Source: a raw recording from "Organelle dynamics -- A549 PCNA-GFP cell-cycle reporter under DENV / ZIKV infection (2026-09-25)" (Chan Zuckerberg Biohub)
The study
Live A549 human lung adenocarcinoma cells, endogenously tagged with PCNA-GFP (a reporter of DNA replication foci and S phase), were left uninfected or infected with Dengue or Zika virus at MOI 5. They were seeded at 70,000 cells per well and imaged in 3D on a combined label-free and light-sheet microscope.

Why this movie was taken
It is one of 33 fields of well C4 (Zika virus, MOI 5); matching fields cover an uninfected well (C2) and a Dengue well (C3). The collection records organelle and cell-cycle markers during infection; this field was not chosen for what it shows. Left: PCNA-GFP, white, gamma 0.55; a projection that may not span the whole cell depth, and the brightest parts can saturate. Right: label-free phase of the same field, one plane. No channel reports which cells are infected. There are 91 frames, 30 min apart, from 3 h to 48 h after infection, at 0.227 µm per pixel. Bleaching, drift and focus are not corrected. Fields of one well can overlap, so they are not independent replicates.

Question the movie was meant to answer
Over this period after Zika virus was added, what happens, if anything, to the PCNA signal, cell division, and the number and shape of the cells?

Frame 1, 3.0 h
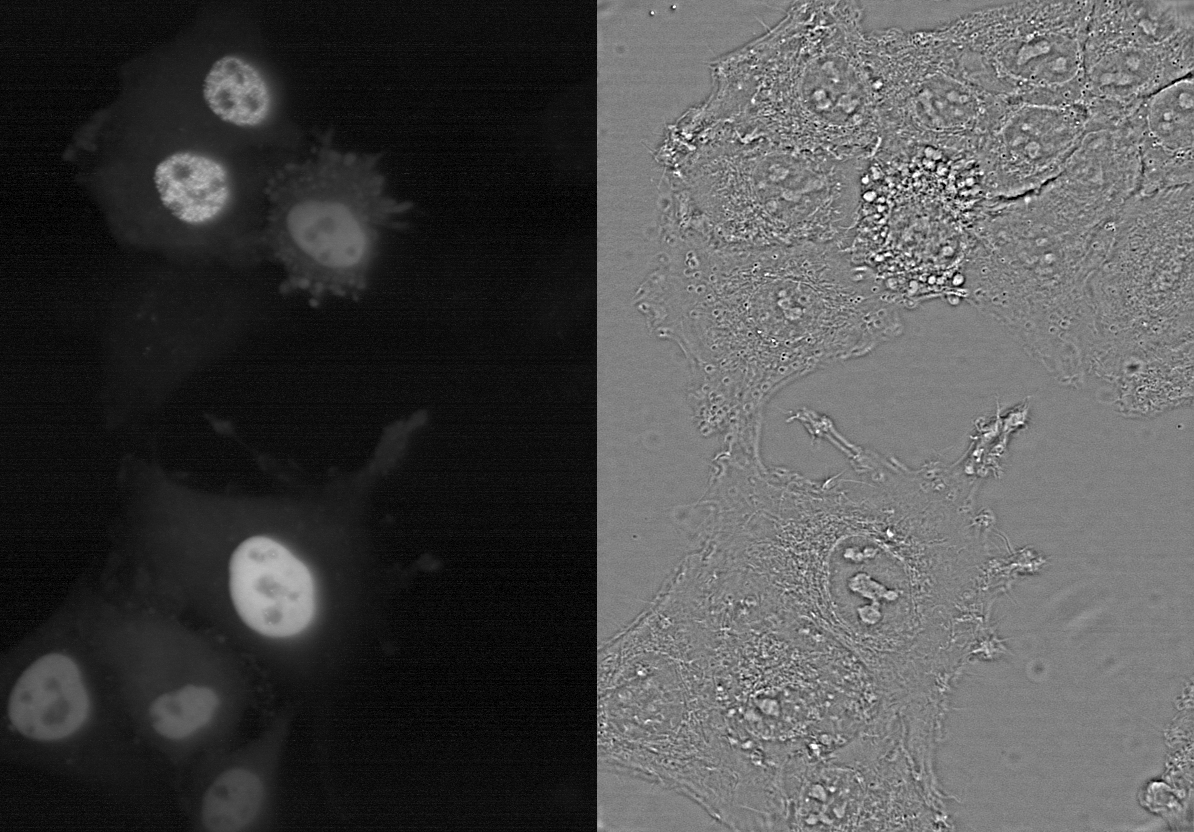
PCNA is the ring-shaped clamp that holds DNA polymerases on their template, so in these A549 lung carcinoma cells its GFP tag reports where the cell is in its cycle. It is diffuse in the nucleus outside S phase, gathers at replication sites during S, and normally disperses through the cell when the nuclear envelope breaks down in mitosis. Zika is an RNA virus that replicates on ER membranes in the cytoplasm, so any effect on PCNA would be indirect, through cell-cycle control, stress or death.

At 3 h the culture is cycling asynchronously. Two neighbouring nuclei are in S phase, their PCNA packed into many fine foci, probably early to mid S. The large, bright, even nucleus below is probably in G2, and the dimmer, smooth ones probably in G1 or quiescent. PCNA stays out of the nucleoli, and no cell is in mitosis. Many cells in the upper sheet have clear nuclei in phase but almost no GFP, so PCNA can report on only some of the population.

Most cells are flat and well spread, with protrusions reaching into open space. One is compact and covered in blebs and vesicles, yet its nucleus is intact; it may be stressed or poorly attached. At 3 h, nothing here can be assigned to Zika.

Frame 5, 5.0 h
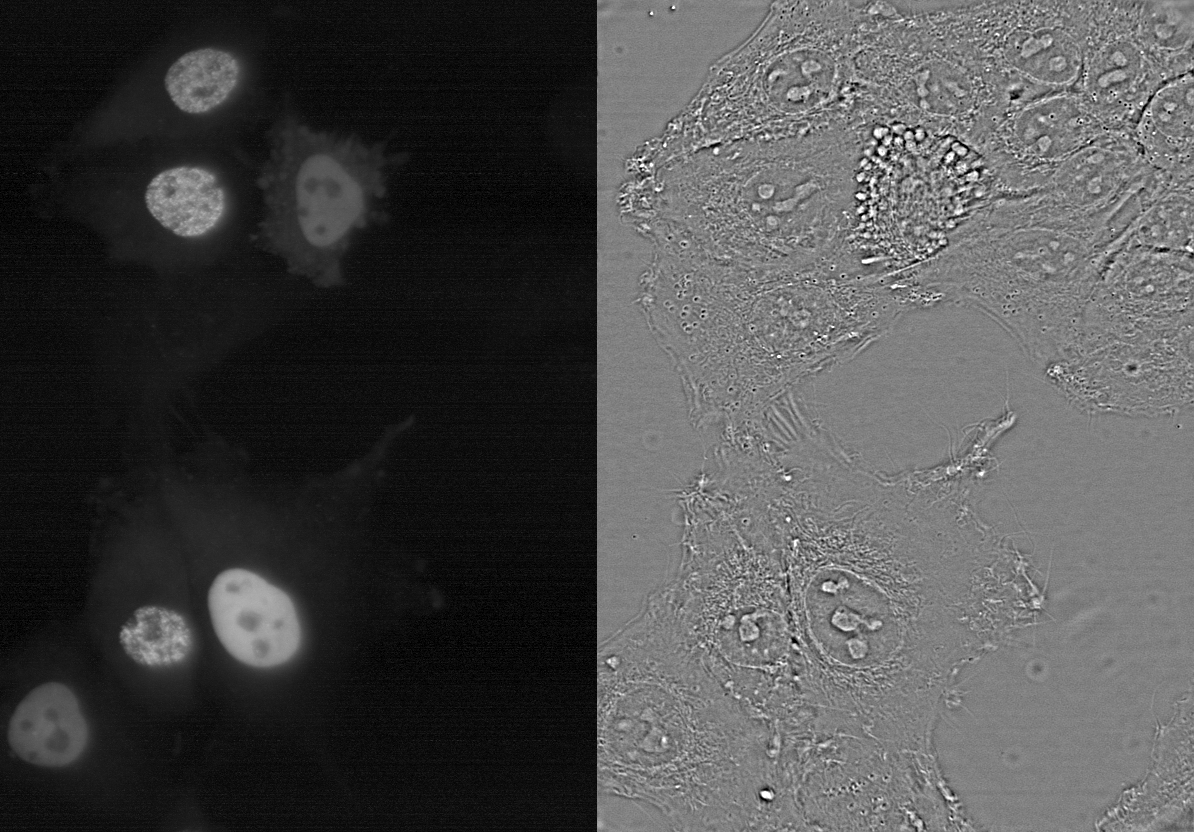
One of the dim lower cells enters S phase, supporting the earlier guess that it was in G1. Its PCNA is still smooth at 4.0 h, breaks into fine foci by 4.5 h and is sharper by 5.0 h. Origins are probably firing and RFC loading clamps onto new forks, drawing on the existing nuclear pool. The cell migrates up against its bright neighbour meanwhile. So early exposure to Zika has not blocked the G1/S transition in this cell, whose infection status is unknown.

The two upper nuclei keep replicating, and the bright nucleus stays foci-free, consistent with G2, without entering mitosis.

In the nearly GFP-negative sheet, a cell at the far edge rounds up at 3.5 h, ringed by retraction fibres, and has flattened by 4.0 h. Two adjacent nuclei lie there by 5.0 h, so it probably divided, though cytokinesis was not captured.

The blebbed cell survives with an intact nucleus and no PCNA foci.

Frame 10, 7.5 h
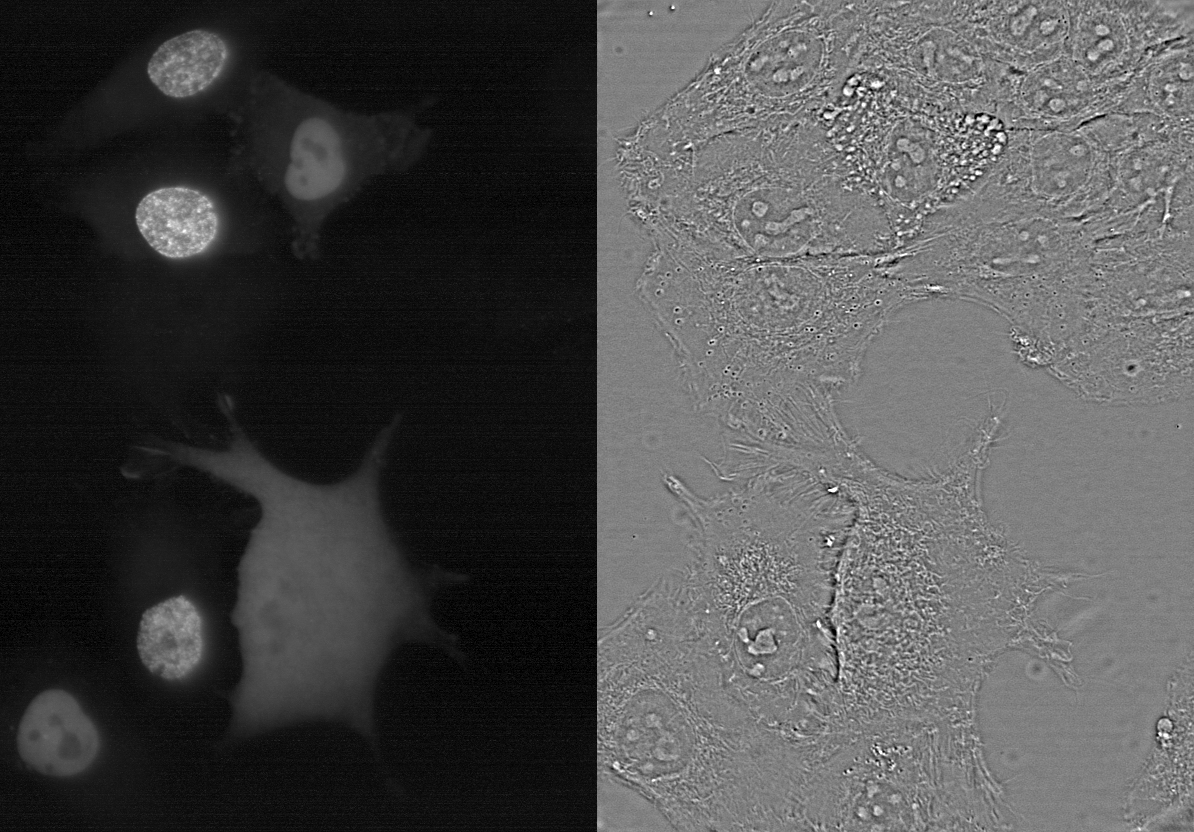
The bright, foci-free cell enters mitosis, confirming that it was in G2. Its PCNA is still confined to the nucleus at 7.0 h, but by 7.5 h it fills the cytoplasm out to the tips of the protrusions. In phase, the nuclear outline is gone and only faint nucleolar remnants persist. The nuclear envelope has therefore broken down, probably after CDK1–cyclin B disassembled its pores and lamina. The signal dims because the same PCNA now spreads through a larger volume; degradation need not be involved. The cell body is drawing in but has not yet rounded, so this is probably prometaphase. Zika exposure has not blocked mitotic entry in this cell.

The lower of the two upper nuclei gathers PCNA into brighter, coarser foci, probably as replication moves from early euchromatin toward mid-to-late domains. The newer S-phase cell still shows fine foci.

The blebbed cell spreads and extends protrusions, with its blebs now limited mainly to its margins, which argues against early death and favours delayed attachment or recovery.

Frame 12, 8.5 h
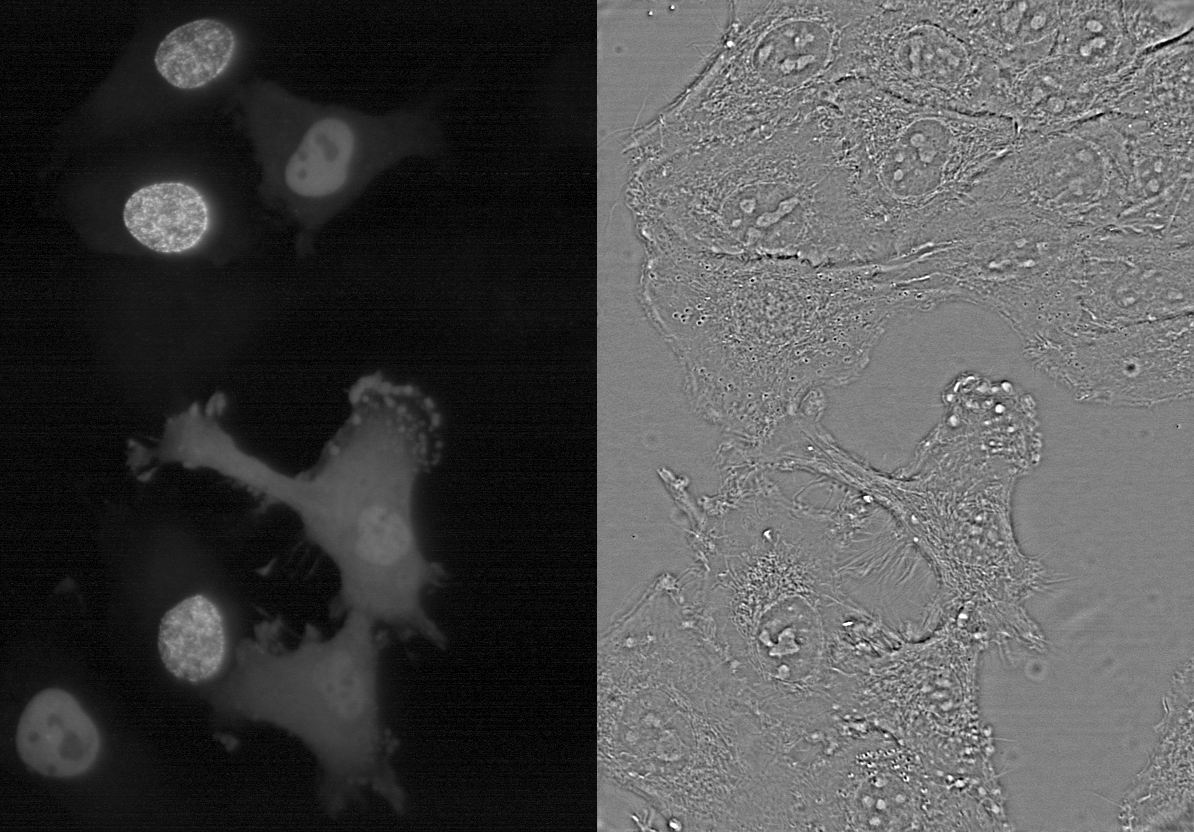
The G2 cell identified earlier completes division, showing that mitosis can run its full course in this cell after Zika exposure. By 8.0 h it has rounded on retraction fibres, with two separated chromosome bands in phase and a slight waist, so it is in anaphase. Cohesin has presumably been cleaved after the spindle checkpoint was satisfied. By 8.5 h two daughters have re-formed nuclei and are already flattening, about 1–1.5 h after envelope breakdown.

PCNA is returning to both nuclei, more strongly in the upper one, while much remains cytoplasmic; nuclear import has probably only just resumed. The upper daughter re-spreads along the surviving tether of the mother's old protrusion, with blebs at its far edge, probably where the cortex is still re-attaching to the membrane.

The three S-phase nuclei keep their foci. The formerly blebbed cell loses nearly all its blebs and flattens into the sheet, supporting recovery. A GFP-poor cell at the sheet's lower edge loses its clear nuclear outline, possibly entering mitosis, though focus could contribute.

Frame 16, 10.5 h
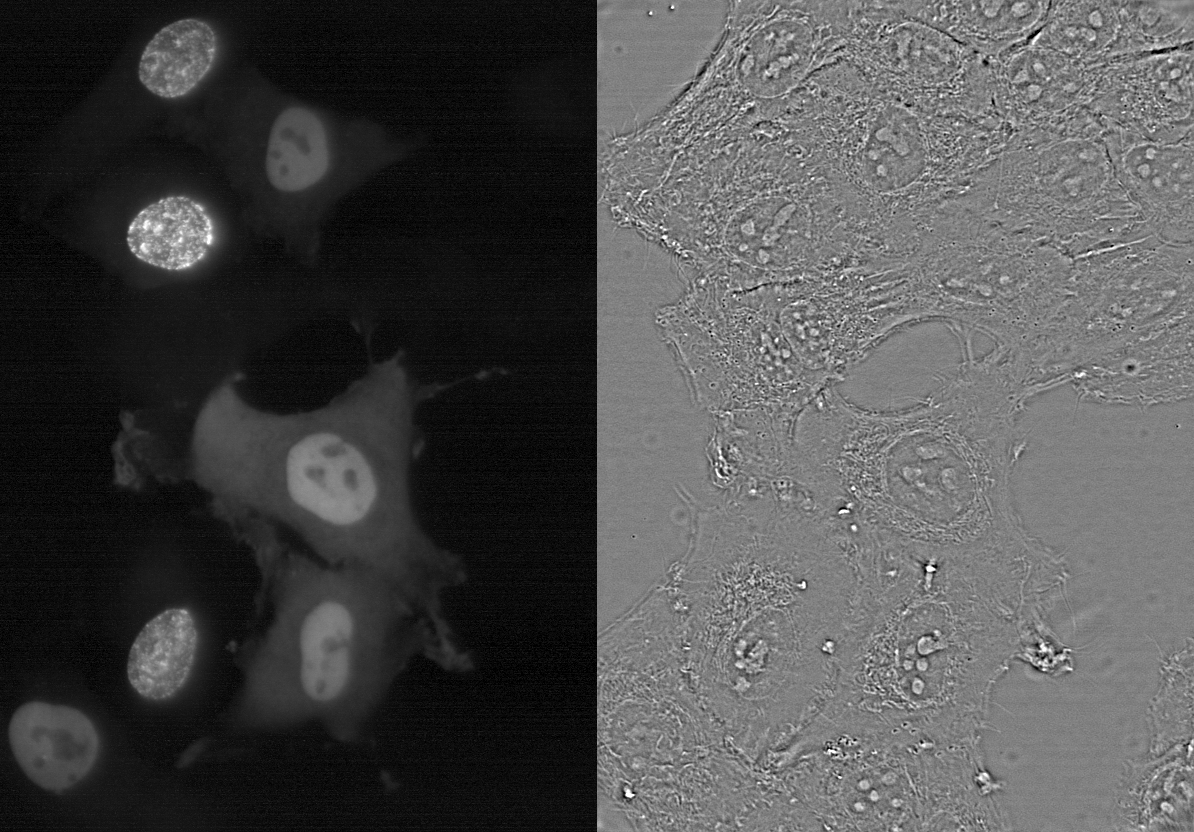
The newborn daughters settle into G1. By 9.0 h both nuclei have regained much of their PCNA, and through 10.5 h they enlarge and stay foci-free, with nucleoli re-forming as PCNA-poor holes. Nuclear import is probably driving this growth as chromatin decondenses. Some PCNA remains cytoplasmic, so re-import is incomplete or the pool is large. The blebs are gone by 9.0 h and both daughters spread flat, consistent with cortical recovery.

The GFP-poor cell at the sheet's lower edge was indeed entering mitosis: it is round at 9.0 h with a metaphase plate and retraction fibres, blebs at 9.5 h, and leaves two adjacent nuclei by 10.5 h. A second sheet cell also shows a plate at 9.0 h and has flattened by 9.5 h; a third, at the far lower edge, rounds and then re-spreads, possibly after dividing.

The lower of the two upper S-phase nuclei develops brighter, coarser foci, some at the nuclear rim, supporting progress into mid-S. Zika exposure has not produced a visible population-wide cell-cycle arrest by 10.5 h.

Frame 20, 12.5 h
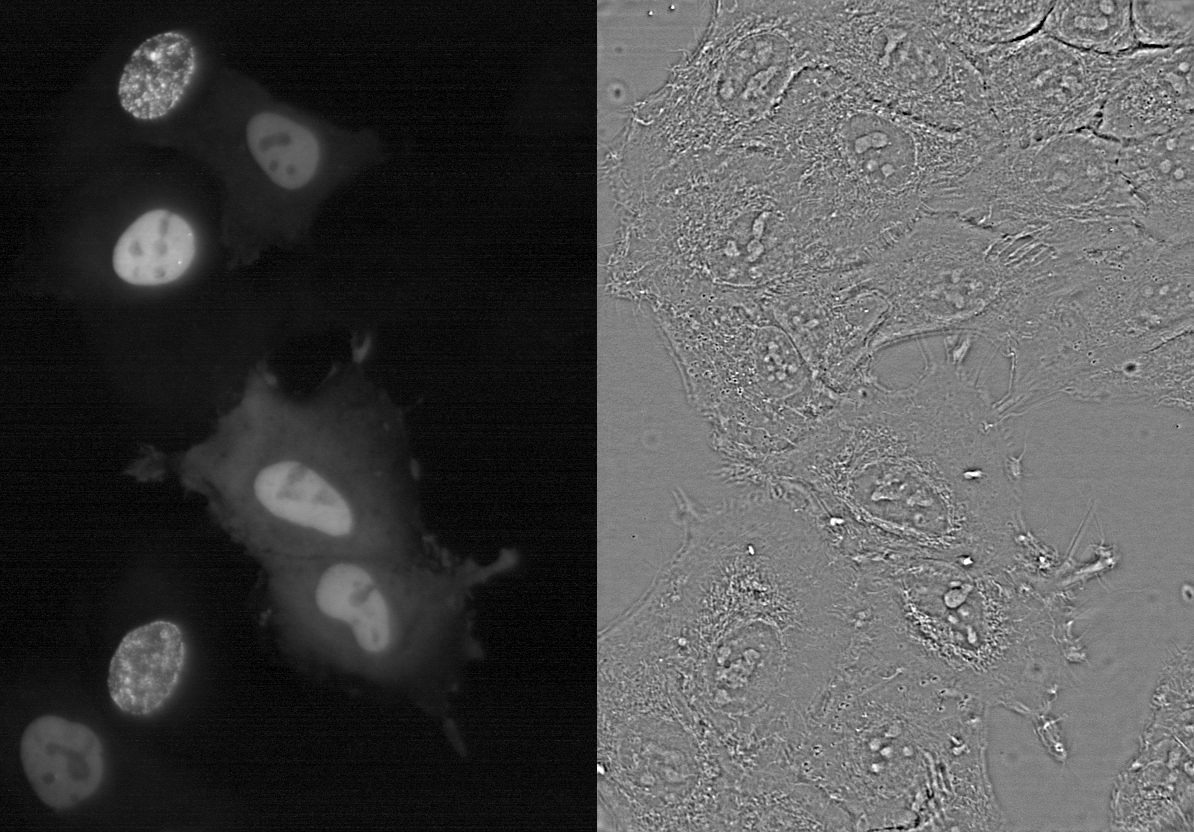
The lower of the two upper S-phase cells finishes replicating and enters G2. Its PCNA foci grow coarser and brighter through 11.5 h, probably marking late-replicating heterochromatin. By 12.0 h they have given way to an even nuclear signal with dark nucleoli, and only one or two small spots remain at 12.5 h. As the last forks terminate, clamps are probably unloaded by the ATAD5 complex and rejoin the nucleoplasmic pool. The nucleus stays bright, so PCNA is redistributed rather than lost. Foci were present from 3 h, giving an S phase of at least 8.5 h, so the pattern called mid-S at 10.5 h was probably already later.

Its upper neighbour reaches coarser foci by 12.5 h, perhaps an hour or two behind. The newer S-phase cell still has mostly fine foci.

Both daughters remain foci-free, consistent with G1, and press closer together; their nuclei elongate and the lower one indents, probably under cytoskeletal forces. Zika exposure has not prevented S-phase completion in this cell.

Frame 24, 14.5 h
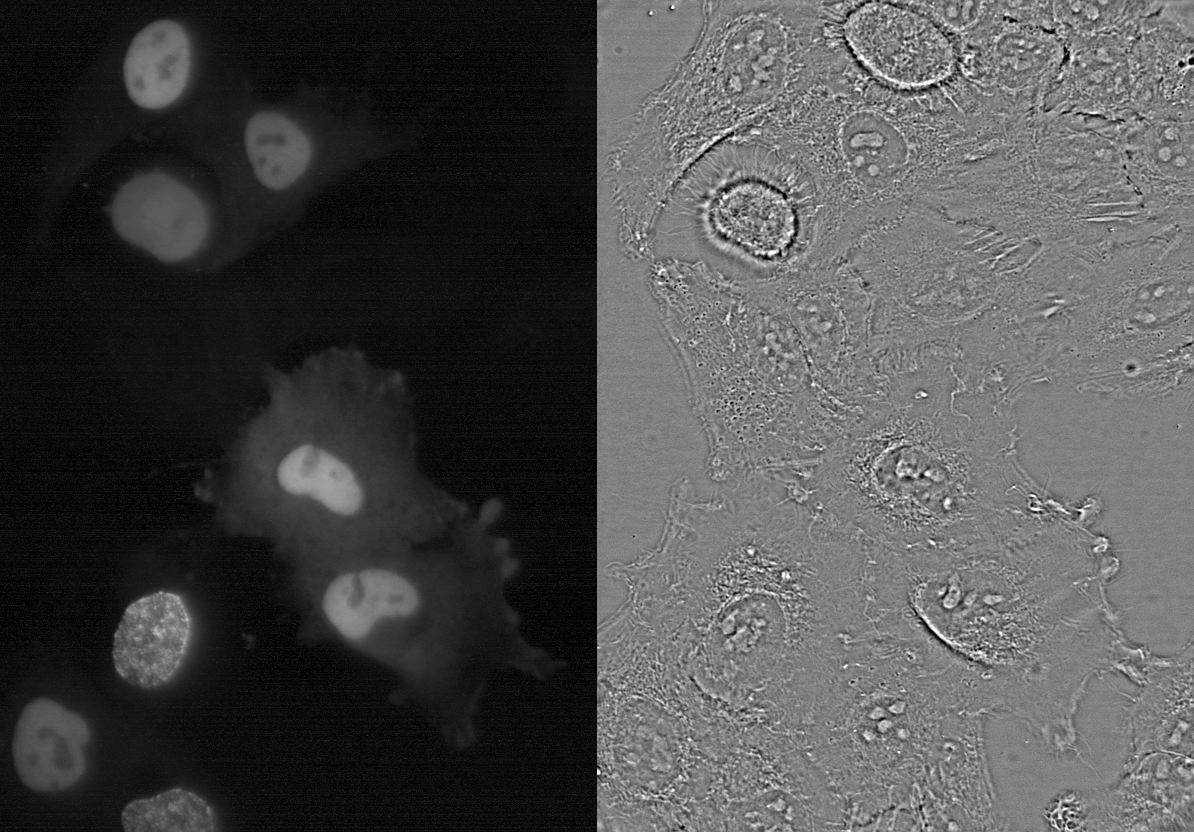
The lower of the two upper cells moves from G2 into mitosis, so a cell whose S phase was followed from 3 h continues into division after Zika exposure. PCNA stays nuclear through 13.5 h, then fills a contracting, angular cell body at 14.0 h, showing that the envelope has broken down. By 14.5 h the cell is round on radial retraction fibres, probably through rising cortical tension and loosened adhesions. Its G2 lasted about 2 h, between 1.5 and 2.5 h given the half-hour sampling.

Its upper neighbour follows, as predicted: foci are coarsest at 13.0–13.5 h and give way to even nuclear PCNA by 14.0 h, after at least 10.5 h of S phase. The newer S-phase cell gains foci at its nuclear rim, suggesting mid-S. Another replicating nucleus moves in at the lower edge.

The GFP-poor sheet also keeps cycling: one cell shows a metaphase plate at 13.0 h, and another is round by 14.5 h. Both daughters remain foci-free about 6 h after division, consistent with G1.

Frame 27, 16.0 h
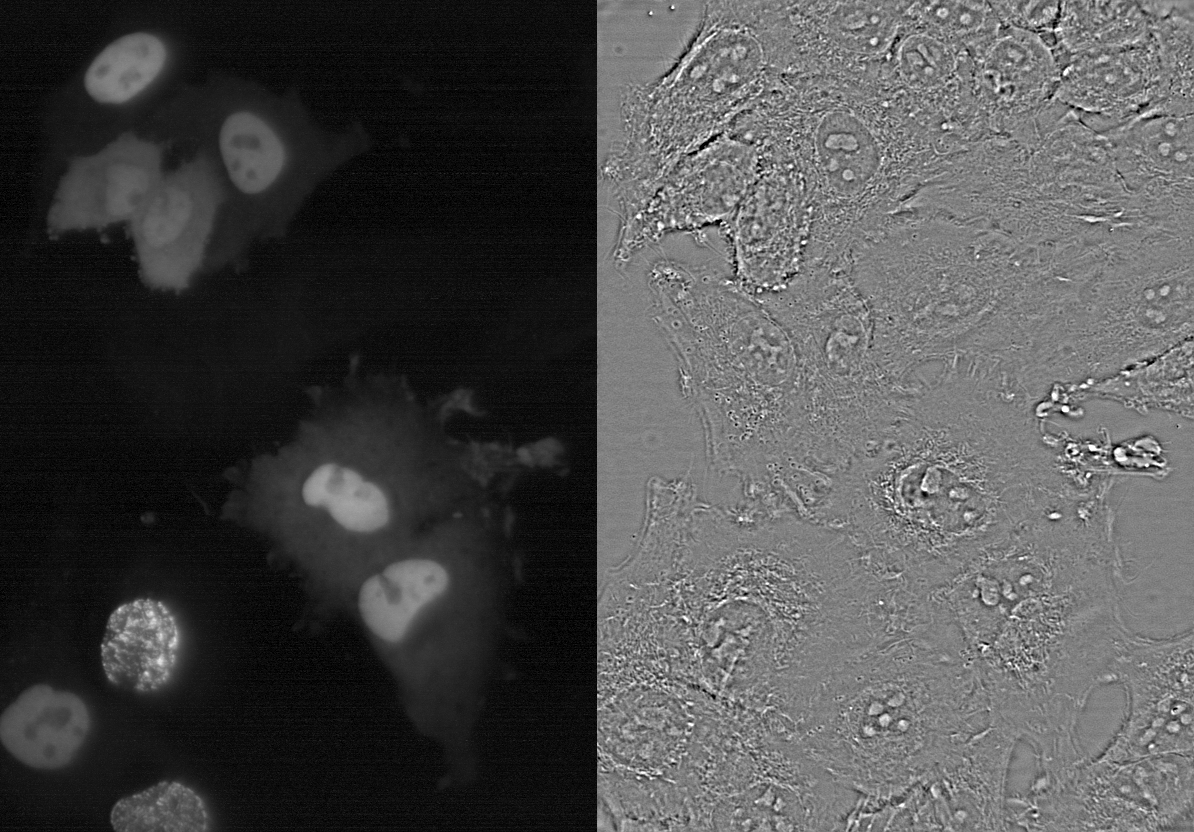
The lower of the two upper cells completes division, so it has now gone from S phase through G2 and mitosis after Zika exposure. By 15.0 h its round body has given way to two angular daughters, filled evenly with PCNA. Faint PCNA-enriched nuclei appear at 15.5 h and sharpen slightly by 16.0 h, when nuclear PCNA is still only about 1.7 times the cytoplasmic level; the daughters of the first division had reached about 2.7 times within about an hour of anaphase. Envelopes have re-formed and import has probably begun, but more slowly. Zika infection lowers several nucleoporins in other work by 24 h (PMC7354628), yet daughters in an uninfected field can show ratios this low 1–2 h after division, so the delay need not be viral.

The cell that entered S phase at 4.5 h now gathers PCNA into coarse, bright clusters, probably mid-to-late S, about 11.5 h after its first foci. The older daughters remain foci-free at 7.5 h, consistent with G1, and still hold cytoplasmic PCNA. The upper neighbour stays in apparent G2 for at least 2 h. The rounded sheet cell flattens by 15.0 h, with neighbouring nuclei nearby, so it probably divided.

